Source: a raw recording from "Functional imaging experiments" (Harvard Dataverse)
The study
The authors image one mushroom body output neuron type (MBON03, MBON04 or MBON22) in 27 tethered Drosophila, single- or group-housed, in five 5-minute trials: alone, second fly out of sight in a waiting room, second fly just let in, and 1 h and 2 h later.

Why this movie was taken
It is epoch 3 of 5 for one MBON03 (MBON-beta'2mp) fly, single-housed (inferred from the label "iso"); the fly's alone trial is its control. Single-plane two-photon imaging in a head-fixed adult female on an air-supported ball. Three panels of one field: top, green, GCaMP6s (calcium); middle, GCaMP6s dF/F, black (0 or less) through purple and orange to pale yellow (2 or more), F0 being each pixel's 20th percentile in this movie; bottom, magenta, tdTomato, calcium-insensitive structural marker. 300 frames, 1.00 s apart, 0 to 300.6 s from scan start, each the mean of 8 raw frames; 0.311 µm/pixel; orientation unknown. Aligned on tdTomato and smoothed; exposed edges filled by reflection. Focal drift, deformation and bleaching are uncorrected, so changes shared with tdTomato may not be calcium. The authors excluded the first minute because laser onset appeared to affect fluorescence. No timed stimulus; walking and encounters are not shown.

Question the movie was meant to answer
Does calcium in MBON03 neurites change over the trial in which a second fly has just been let in, and if so where and when, beyond changes shared with tdTomato?

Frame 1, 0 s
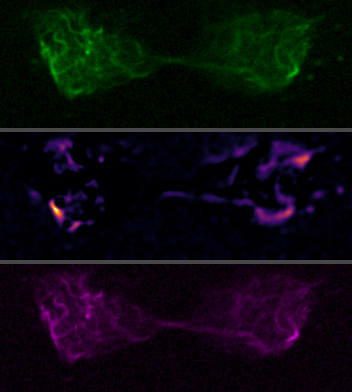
MBON03 is a glutamatergic mushroom body output neuron, known from other work to have one cell per hemisphere, whose dendrites fill β′2m and β′2p on the opposite side of the brain and whose axon leaves the lobes for neuropil dorsal to them (PMC4273437). There the dendrites collect cholinergic input from Kenyon cells, and dopamine neurons of the PAM cluster can change the strength of those synapses. Activating the glutamatergic group that includes MBON03 drives avoidance (PMC4416108), although the lines that omit one of its members did not do so significantly (PMC4273436), so its own contribution is less certain. The experiment asks whether calcium in these neurites shifts once a single-housed fly has company, and the alone trial is the comparison.

The plane cuts two arbors of fine, twisting branches, probably one in each hemisphere and so from two different cells, joined by a thin strand that probably carries the neurites of both across the midline. GCaMP6s and tdTomato mark nearly the same branches, so most of the brightness pattern here reflects neurite density and membrane in focus rather than activity.

Relative to its own low level later in the movie, GCaMP6s is raised in patches: strongest on the outer edge of one arbor, along the outer side of the other, and weakly in the connecting strand, while the first arbor's medial part sits at or below baseline. Such sharp-edged patchiness could be local calcium, but a slightly different focal plane, unbleached indicator or laser onset could equally produce it. One frame cannot separate these.

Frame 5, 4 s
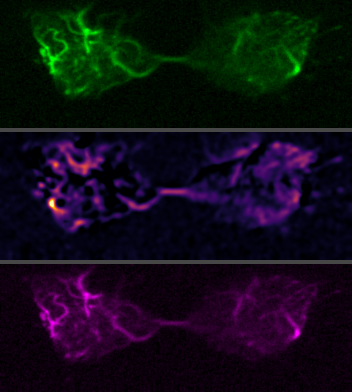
The brain tissue most likely moves through the imaging plane here, bringing different parts of MBON03 into focus. Between 3 and 4 s a thick branch in the first arbor and the curved neurite on its medial side sharpen in both GCaMP6s and tdTomato, while the long strand running from the connecting neurite along the edge of the second arbor fades in both. Calcium cannot brighten tdTomato, and branches do not grow in a second, so the new dF/F along the curved neurite is mainly structure arriving in the plane. A brain movement, perhaps from walking, gut or muscle contraction, could do this. It also strengthens the focal-plane reading of the first frame's patchiness.

The earlier step differs: from 0 to 1 s GCaMP6s rises in both arbors and the connecting neurite with little change in tdTomato, then mostly holds until 3 s. That could be a shared calcium rise, but its timing at scan start fits the laser-onset effect equally well, so it is not evidence of a response to the second fly.

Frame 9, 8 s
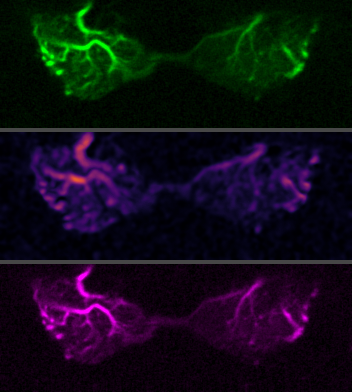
The brain moves again and then nearly settles, carrying MBON03's larger branches into the plane. The main step comes between 4 and 5 s, when the thick trunk entering the first arbor and the arched branch beside it appear in both GCaMP6s and tdTomato. From 5 to 8 s the shift is slower: the arched branch sharpens toward the arbor's outer edge, the long strand along the second arbor returns, and the connecting neurite fades, again in both markers. These branches are probably main dendritic trunks, already present but out of focus.

The black patches in dF/F vanish at 5 s, so the neuron now probably lies near its usual depth for this movie, which supports the focal-plane explanation of the early patchiness. A modest, widespread dF/F remains in both arbors and weakens by 8 s. That could be a falling calcium level, but the continuing focus shift, bleaching and laser onset fit too; nothing points to a separate response to the second fly.

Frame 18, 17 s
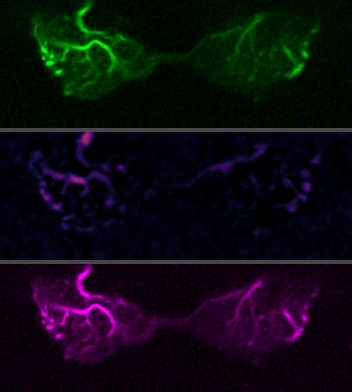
MBON03's GCaMP6s signal sinks across both arbors and the connecting neurite, and this time the fall goes beyond what tdTomato shares. TdTomato looks much the same at 8 and 17 s, so similar branches are in focus, yet the faint dF/F that filled the fine branches is nearly gone and persists mainly on the trunk, arched branch, outer-edge swellings and the second arbor's long strand. A decline in resting calcium in both arbors would do this, as would GCaMP6s fading faster than tdTomato after laser onset. The timing, inside the excluded first minute, favours neither a response to the second fly nor any firm reading.

A brief interruption at 10 to 11 s is mostly movement. DF/F jumps in the outer part of the arched branch and far end of the trunk while the trunk's lower bend goes dark, and tdTomato dims in that bend too. Opposite changes along one neurite suggest tilt through the plane rather than a local calcium event. By 12 s it largely reverses.

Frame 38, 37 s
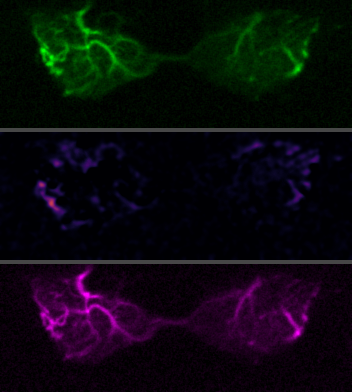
MBON03 probably has a brief calcium rise across both arbors here, the first clear rise after the fall that followed scan start, and the brain moves as it begins. Fine branches sit at or below baseline at 20 and 24 s. At 25 s the plane slips toward looped outer branches in both markers; at 26 s, while it is still displaced, GCaMP6s is already up in the second arbor, and by 27 s the plane is back and the signal is raised throughout both arbors and faintly in the connecting strand. Between 24 and 27 s, at matched depth, GCaMP6s gains about 43% in the first arbor and 64% in the second while tdTomato gains only 7 to 8%. At 30 s the signal lingers mostly in the second arbor, and by 34 s it is almost gone. A decay over several seconds suits GCaMP6s, and bleaching cannot produce a rise. Joint involvement of two cells suggests shared drive, perhaps Kenyon cell input or a change in the fly's state, but without behaviour it cannot be tied to the second fly, and it falls in the excluded minute.

Between 34 and 37 s the brain shifts again: outer-edge swellings in the first arbor give way to looped branches in both markers, so the bright dF/F there is mainly structure entering the plane. GCaMP6s has begun to lift in both arbors by 37 s, however, by about a quarter within a second against 3 to 4% for tdTomato.

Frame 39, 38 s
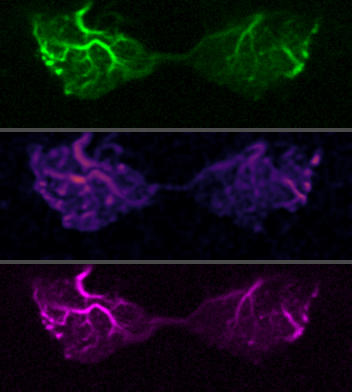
MBON03 probably has a second shared calcium rise, coinciding with another brain movement. Over about two seconds, from 36 to 38 s, GCaMP6s in the fine branches climbs by nearly 60% in both arbors and by almost half in the connecting strand, while tdTomato there gains 9% or less. The dF/F spreads through fine branches that were at or below baseline a second earlier, including the first arbor's branches farthest from the trunk and its medial loop.

The peaks are less trustworthy: the trunk and the outer part of the arched branch brighten in tdTomato too, and the outer-edge loops break into swellings in both markers, so structure entering the plane adds to the dF/F there.

As at 27 s, both arbors rise together, which suits common input or a change in the fly's state. A bout of movement could both shift the brain and drive MBON03, and in other flies walking raises activity across all brain regions (PMC10168698), but that remains a guess without behaviour. The rise still falls in the excluded minute, and one frame cannot show how long it lasts.

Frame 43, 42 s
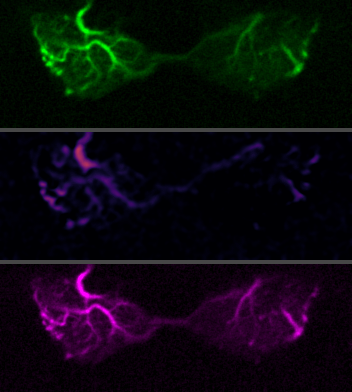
MBON03's second shared calcium rise probably ends here, clearing over about 4 s. GCaMP6s in the second arbor's fine branches weakens by 39 s, is patchy by 40 s and is back at baseline by 42 s, while tdTomato there keeps nearly the same branches and brightness, so loss of focus does not explain the fall. The first arbor holds until 39 s, then declines. This pace suits a brief calcium rise being cleared, slowed by GCaMP6s' own decay, and supports reading 38 s as partly calcium.

The first arbor outlasts the second, whereas after 27 s the second outlasted the first, so neither side is consistently slower. Different drive to the two sides or slight tilt could explain this.

The remaining dF/F is mostly structural: it sits on the trunk's bend, strongest from 40 s, and on the outer-edge swellings, as the brain shifts and the arched branch's outer part dims in both markers. Nothing links the event to the second fly.

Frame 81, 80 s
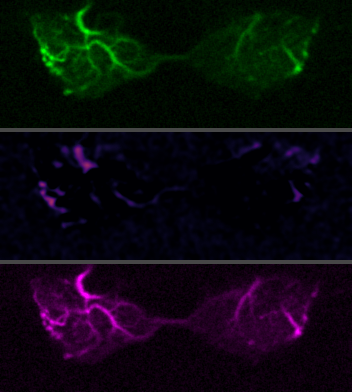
MBON03 probably keeps producing brief calcium rises shared by both arbors, each clearing within several seconds. By 48 s GCaMP6s is up across the second arbor's fine branches and the connecting strand; the first arbor is patchier, with its peaks on the trunk's bend and outer-edge swellings, so focus shift contributes there. By 55 s most fine branches are back at baseline. A rise builds from 57 s and peaks near 62 s, more evenly through both arbors and the strand: GCaMP6s gains 27% in the first arbor and 58% in the second since 55 s, tdTomato only 2 to 5%. It has gone by 67 s.

A further rise, about as large, follows at once. From 67 to 70 s GCaMP6s climbs by 25% in the first arbor and 37% in the second, with 3% in tdTomato; it persists to 72 s and has drained from the second arbor by 76 s. The brain shifts at 68 to 70 s, so the flare on the trunk's bend and outer swellings is partly structural, but the second arbor's even glow is not. The weak signal at 74 s is the tail of this event.

The peaks near 62 and 70 s lie beyond the excluded minute, so laser onset alone is a poor explanation. Recurrence suggests ongoing shared drive, perhaps Kenyon cell input or bouts of movement.

At 80 s fine branches are quiet; dF/F remaining on the trunk's bend and outer edges is probably mostly structural.

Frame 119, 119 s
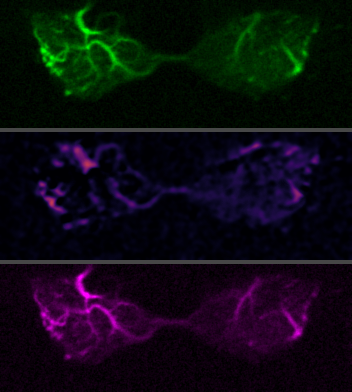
MBON03 stays quiet until about 87 s, then probably resumes small calcium rises shared by both arbors, ending with a larger one under way at 119 s. The large brain movement of 85 to 88 s takes the trunk, arched branch and outer-edge swellings out of focus in both markers, and they are back by 90 to 93 s. When the usual view returns, both arbors are raised: compared with quiet moments at the same depth, GCaMP6s at 91 s is higher by 22 to 26% while tdTomato is unchanged. Further rises come at 101 s (about 30%), 107 s (about 20%) and 114 s (about 20%), each clearing within a few seconds. Signal outside the neuron jumps in both markers at 99 s, but it has gone by 101 s, when the second arbor is still raised, so that rise is probably calcium.

From 117 s GCaMP6s climbs again, mainly in the second arbor, where the fine branches go from patchy to broadly raised along with the connecting strand and the first arbor's medial loop, while tdTomato stays flat or slightly dimmer. The first arbor's central fine branches remain near or below baseline in dF/F, so drive to the two cells may differ, or tilt may hide part of the rise.

Activity thus remains intermittent two minutes in, in small steps, with nothing yet to tie it to the second fly.

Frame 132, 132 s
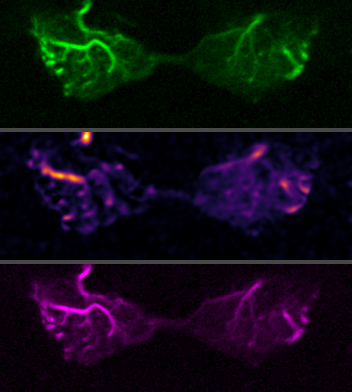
MBON03 probably lets the 119 s calcium rise decay over about five seconds and then begins a broader one across both arbors. The first of these peaks at 120 s. DF/F drops sharply at 121 s, but tdTomato dims there too, by 10 to 12%, so part of that drop is a brief loss of focus; measured against tdTomato, the second arbor's signal declines smoothly to near baseline by 125 s, a pace suiting GCaMP6s. Between 120 and 125 s, with tdTomato back to its starting brightness, GCaMP6s has lost 19% in the second arbor and 12% in the first.

The new rise starts in the second arbor at 127 to 128 s and is strong by 130 to 132 s; the first arbor's fine branches follow more weakly and patchily. From 125 to 132 s GCaMP6s gains 41% in the second arbor and 26% in the first, tdTomato 8 to 11%, so the accompanying shift in depth explains only part of it.

The brightest dF/F is mainly structure: the outer part of the arched branch, the trunk's far end and the second arbor's long strand also sharpen in tdTomato, while the medial loop and connecting strand lose focus. The rise resembles earlier intermittent ones, so nothing marks it as a response to the second fly.

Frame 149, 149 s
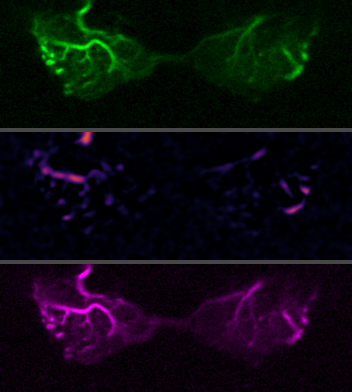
MBON03's calcium rise, under way by 128 s, probably strengthens to a high at 136 to 138 s, then clears by 146 to 149 s. It is clearest in the second arbor's fine branches, where GCaMP6s is 12% higher at 138 s than at 132 s for 3% in tdTomato, weak by 141 to 143 s and at baseline by 149 s. The brain shifts depth at 135 s, bringing the curved medial and connecting neurites into the plane, then returns. The apparent dip there is mechanical: GCaMP6s in the arbors falls by only 1 to 2% while tdTomato falls by 6 to 7%, so calcium did not pause. TdTomato shows similar branches at 138 and 149 s and dims by 8 to 9% while GCaMP6s drops 39% in the second arbor and 27% in the first, so lost focus explains little of the fall. The rise stays above half its height for about 13 s, longer than earlier events, which suggests sustained drive to both cells.

DF/F persists on the trunk, the arched branch's outer part and the second arbor's outer edge, so it is largely structural. It has weakened there at matched focus, so the peaks at 132 s also held some calcium. Nothing ties the event to the second fly.

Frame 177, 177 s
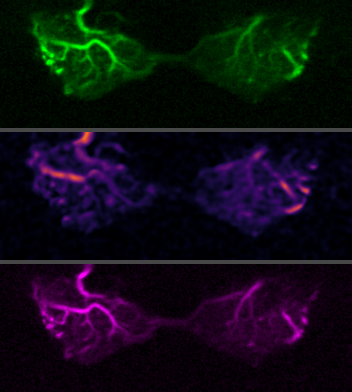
MBON03 probably has three more calcium rises shared by both arbors. After a quiet point at 153 s, GCaMP6s lifts by about a third through the fine branches on both sides by 158 s with tdTomato nearly flat, then falls back by 162 s. It rises again at 167 s and holds to 173 s. At 168 s the brain moves and the curved medial neurite appears in both markers, but the raised signal persists once the usual branches return: between 162 and 172 s, at matched depth, GCaMP6s is up by about 25% in both arbors and tdTomato by 1 to 3%.

Both arbors then drop close to baseline by 175 s, GCaMP6s losing 16% in the first and 24% in the second, before a third rise starts within a second or two and is strong at 177 s, up 43% in the second arbor and 17% in the first. TdTomato changes by 6% or less across these steps. A separate start every ten seconds or so points to repeated drive rather than one long rise.

The connecting strand gains 21% between 175 and 177 s while its tdTomato does not change, although it looks dim in dF/F, so the rise is not confined to the arbors.

Intermittent shared activity thus continues, without evidence linking it to the second fly.

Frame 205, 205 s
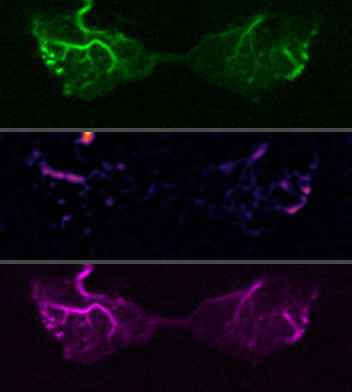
MBON03's 177 s calcium rise probably continues to 181 s and eases by 185 to 186 s, and two more shared rises follow before both arbors quieten at 205 s. At 186 s GCaMP6s in the first arbor's fine branches is near baseline and lingers faintly in the second. It then builds from 187 s to a peak at 189 to 190 s: the second arbor glows evenly, 40% above quiet moments at the same depth with 3% in tdTomato, while the first arbor gains about 9%. By 191 s the brain has swung the other way and the arched branch's outer part flares in both markers, so the patchy look is mechanical, yet the second arbor is still raised by about 30% at this new depth. The rise therefore spans both depths and clears by 194 to 195 s.

The next rise, at 200 to 202 s, is again most even in the second arbor and has gone by 205 s: GCaMP6s falls by 23 to 24% in both arbors against 6% for tdTomato, so this is probably calcium leaving the cytosol rather than lost focus. The connecting strand is easiest to see at some depths, so its appearance in dF/F alone says little about whether calcium spreads along it.

Nothing ties these rises to the second fly.

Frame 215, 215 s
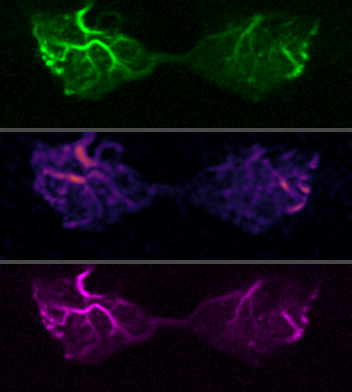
MBON03 probably begins another calcium rise shared by both arbors between 213 and 215 s, together with a brain movement. GCaMP6s gains about 21% in the fine branches of each arbor and in the connecting strand while tdTomato there changes by 2% or less, so focus is a weak explanation for the broad lift. In the first arbor the brain shift adds to the brightest parts: the curved medial neurite and the trunk's bend sharpen in both markers, while the arched branch's outer end fades in tdTomato.

Before this both arbors are mostly quiet, apart from a small rise at 209 to 211 s. It is clearest in the second arbor, where GCaMP6s is 19% higher at 210 s than at 207 s against 4% in tdTomato; the first arbor gains 14%, and both have eased by 212 to 213 s. At about three seconds it is among the shortest events here, but it is probably calcium.

As at 38 s, movement and a bilateral rise coincide. A bout of activity by the fly might produce both, though depth change could exaggerate the link. Without behaviour, the rise cannot be assigned to the second fly.

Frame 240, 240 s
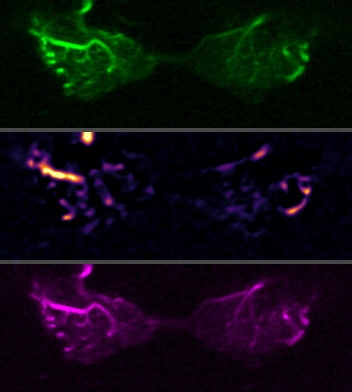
MBON03's 215 s calcium rise probably eases by 220 s, and a second, longer spell of raised calcium follows from 221 s and drains away by 240 s. At 220 s GCaMP6s has fallen by 14 to 17% in the two arbors with tdTomato unchanged. One second later the brain shifts and the signal is up again on both sides, although tdTomato in the second arbor is now 8% dimmer, so the jump is not focus. The brain rocks again at 226 to 228 s, bringing the curved medial neurite and trunk's bend into the plane; dF/F looks weak there because tdTomato drops by 7 to 9%, but GCaMP6s does not fall with it, so calcium is probably still high in both cells. The second arbor remains raised at 231 to 233 s, then declines: between 232 and 240 s it loses 20% of its GCaMP6s against 2% of its tdTomato.

The first arbor's fine branches look patchy in dF/F at 219 and 223 s and mostly dark by 240 s, yet relative to tdTomato they stay above baseline until about 236 s, so tilt or depth hides part of their activity.

The intense dF/F on the arched branch's outer part and trunk's far end is mainly structural: both sharpen in tdTomato and stay bright as the second arbor falls quiet. Nothing ties this activity to the second fly.

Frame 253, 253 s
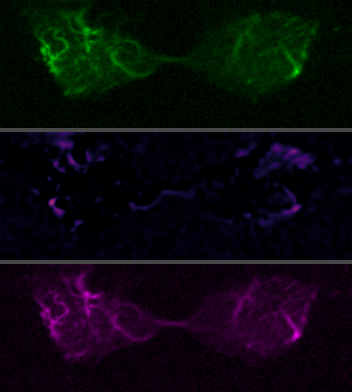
MBON03 probably stays quiet here until a large brain movement, between 251 and 253 s, brings a different level of both arbors into the plane. From 240 to 249 s the fine branches hold only faint, patchy dF/F, and by 251 s they are almost all at baseline. The dF/F on the arched branch's outer part dips at 244 s, recovers at 247 s and falls by 251 s. TdTomato thins there at the dips, so small depth shifts probably explain much of this; a calcium decline may add to it.

At 253 s the trunk and arched branch give way to looped outer branches, and the curved medial and connecting neurites sharpen, in both markers. The new dF/F along the second arbor's outer part also accompanies fine branches appearing in tdTomato, so it is not good evidence of calcium. Its resemblance to the scan-start pattern (outer edges raised, first arbor's medial part dark) further supports a focal cause for that early patchiness. Nothing points to the second fly.

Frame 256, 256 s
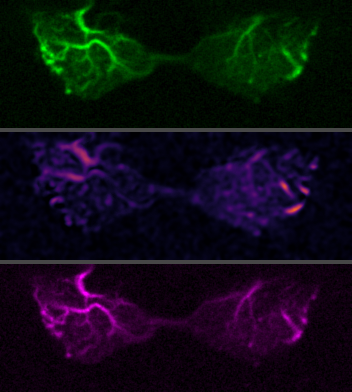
MBON03 probably begins another calcium rise while the brain rocks between two depths. The plane swings partly back toward its usual level at 254 s, out again at 255 s, and by 256 s the trunk, arched branch and second arbor's forked branch are sharp again in both markers.

This rocking allows a useful comparison. TdTomato shows nearly the same displaced branches at 253 and 255 s and brightens by only about 3%, yet at 255 s GCaMP6s is higher by 25% in the second arbor's fine branches, by 26% in the first arbor's and by 35% along the connecting strand. The rise is already visible at 254 s and remains at 256 s, so it spans both depths and focus explains it poorly.

Both cells therefore join at about the same time. The first arbor's centre stays dark in dF/F at 254 to 255 s only because displaced, dimmer structure is being compared with its usual level; GCaMP6s rises there as well. The peaks on the trunk, arched branch and second arbor's outer edge are probably partly structural. Movement and activity again coincide, perhaps through a bout of behaviour, but nothing identifies the second fly as the cause.

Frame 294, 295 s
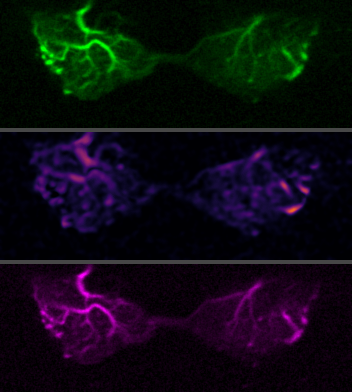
MBON03 probably stays intermittently active through this stretch, with little full rest. The rise that began near 254 s holds to 260 s, eases slightly, recovers briefly at 263 s and falls by 266 to 268 s, most in the second arbor. Activity returns at 269 s and lasts to about 280 s with a peak at 276 s, then declines to a quiet point at 287 to 288 s before a further rise in both arbors by 295 s. Signal outside the neuron also lifts near 256 and 276 s, in both markers, but it is too small to account for these peaks: with it removed and depth matched, GCaMP6s is 26% and 41% above quiet moments in the first and second arbors at 259 s, and 20% and 37% at 276 s, with tdTomato within 3%. The last rise is equally convincing, at 25 to 27% in both arbors between 288 and 295 s with tdTomato flat.

At 278 to 284 s the brain tilts or shifts. The arched branch's outer part and trunk's far end flare in both markers and the first arbor's fine branches go dark in dF/F while the second stays raised. Against quiet moments at that same displaced depth, the first arbor is still about 15% higher at 281 s, so its silence is mechanical.

The rises look like those earlier in the trial, and nothing in this interval points to the second fly.

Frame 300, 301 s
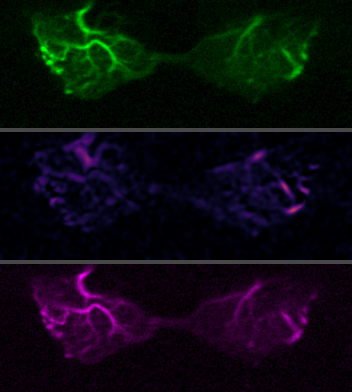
MBON03's last calcium rise probably peaks at 297 s and is still above rest when the recording ends. GCaMP6s in the second arbor's fine branches gains 18% from 295 to 297 s against 5% in tdTomato, and the connecting strand joins, while the first arbor rises only modestly. Since the quiet point at 288 s the two arbors have gained roughly a quarter to a half. The drop at 298 s is mostly a loss of focus or blur, because tdTomato in the second arbor falls by 11% as GCaMP6s falls by 13%. By 301 s tdTomato there remains 8% dimmer than at 295 s, so the darker dF/F overstates the decline; relative to tdTomato some calcium has left the cytosol, at a pace suiting GCaMP6s decay, but both arbors stay above their level at 288 s.

The second arbor's outer-edge branches also brighten and dim with little change in tdTomato up to the peak, so they probably carry calcium on top of a structural offset; the same may apply to the first arbor's trunk.

MBON03 thus probably shows brief rises throughout, shared by both cells and often larger in the second arbor. This fly's alone and waiting-room trials contain bilateral rises of the same kind and at least the same size, so nothing here is specific to the second fly's arrival, and without behaviour no single rise can be assigned to it.

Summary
MBON03 collects Kenyon cell input on fine dendritic branches and carries it out of the mushroom body; the glutamatergic group it belongs to drives avoidance (PMC4416108). Each cell's dendrites lie opposite its cell body (PMC4273437), so the two arbors probably belong to two cells. Both show intermittent calcium on top of strong brain movement. From 0 to 8 s, tissue moved through the plane, replacing outer branches with main trunks in both markers. By 17 s GCaMP6s had fallen beyond tdTomato; all five of this fly's trials start with such a fall, which suits laser onset or bleaching. Probable shared rises then peaked at about 27, 38 to 39, 48, 62, 70, 91, 101, 107, 114, 120, 138, 158, 170, 177 to 181, 189, 201, 210, 215, 222 to 231, 254 to 260, 263, 270 to 276 and 297 s. Most lasted a few seconds; that near 138 s lasted about 13 s at half height. Quiet points included 20 to 24, 55, 78 to 86, 153 and 251 s. Movement returned repeatedly, notably at 85 to 88, 168, 226, 251 to 256 and 281 s.

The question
Yes for change, no for cause. Calcium in MBON03 probably rises and falls throughout: GCaMP6s in the fine branches of both arbors gains 20 to 50% in most rises while tdTomato at matched depth usually changes by less than 8%. The best evidence is at 55 to 67, 67 to 76, 138 to 149, 172 to 177, 253 to 255 and 288 to 297 s. After the first two minutes GCaMP6s in the fine branches averages about 10 to 14% higher than in the second minute, more in the second arbor, so activity becomes more sustained, with a lull at 248 to 252 s. Bleaching alone fails because rises recur. Trunk and outer-edge peaks are largely structural.

The controls argue against a response specific to company. The same fly alone shows bilateral rises just as synchronous and somewhat larger: the fine-branch signal relative to tdTomato spans about 1.6-fold both alone and with the second fly in the waiting room, against 1.4-fold here. Counted the same way after the first minute, there are 11 peaks alone, 13 in the waiting-room trial and 15 here, too few to separate from one trial each. The alone trial also shifts from quiet to active, at about 118 s, so the later increase here is not special. Absolute calcium levels cannot be compared between movies, and behaviour is not shown.

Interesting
First, the two cells are tightly coupled: after the first minute their signals relative to tdTomato correlate at 0.87 with no lag at one-second resolution, and at 0.78 once depth and bleaching are regressed out. Common drive, such as bilateral Kenyon cell activity or a change in the fly's state, would do this. The second arbor swings more here, but background and tilt could cause that. Confidence is moderate to high for sharing, low for asymmetry. Fast volumetric imaging, with one side's Kenyon cells silenced, would test it.

Second, rises tend to begin as the brain moves. Movement between frames correlates with the same second's calcium increase at 0.35 here, more than under any time shift tested, and weakly positively in the fly's other four trials (0.12 to 0.39). Walking could both shift the brain and drive MBON03; in other flies all brain regions are more active during walking (PMC10168698). Depth change could exaggerate the link. Confidence is moderate for the coincidence, low for the cause. Ball tracking and calcium-insensitive GFP controls would separate these.

Third, the connecting strand follows the arbors closely (correlation 0.93 with their mean), including rises in which it looks dim in dF/F, such as 177 s. Calcium therefore probably spreads along the crossing neurites in most rises rather than staying in the dendrites. Confidence is moderate to low, because out-of-focus light from the arbors could contribute. Voltage imaging, with local Kenyon cell stimulation, would show whether signals spread.

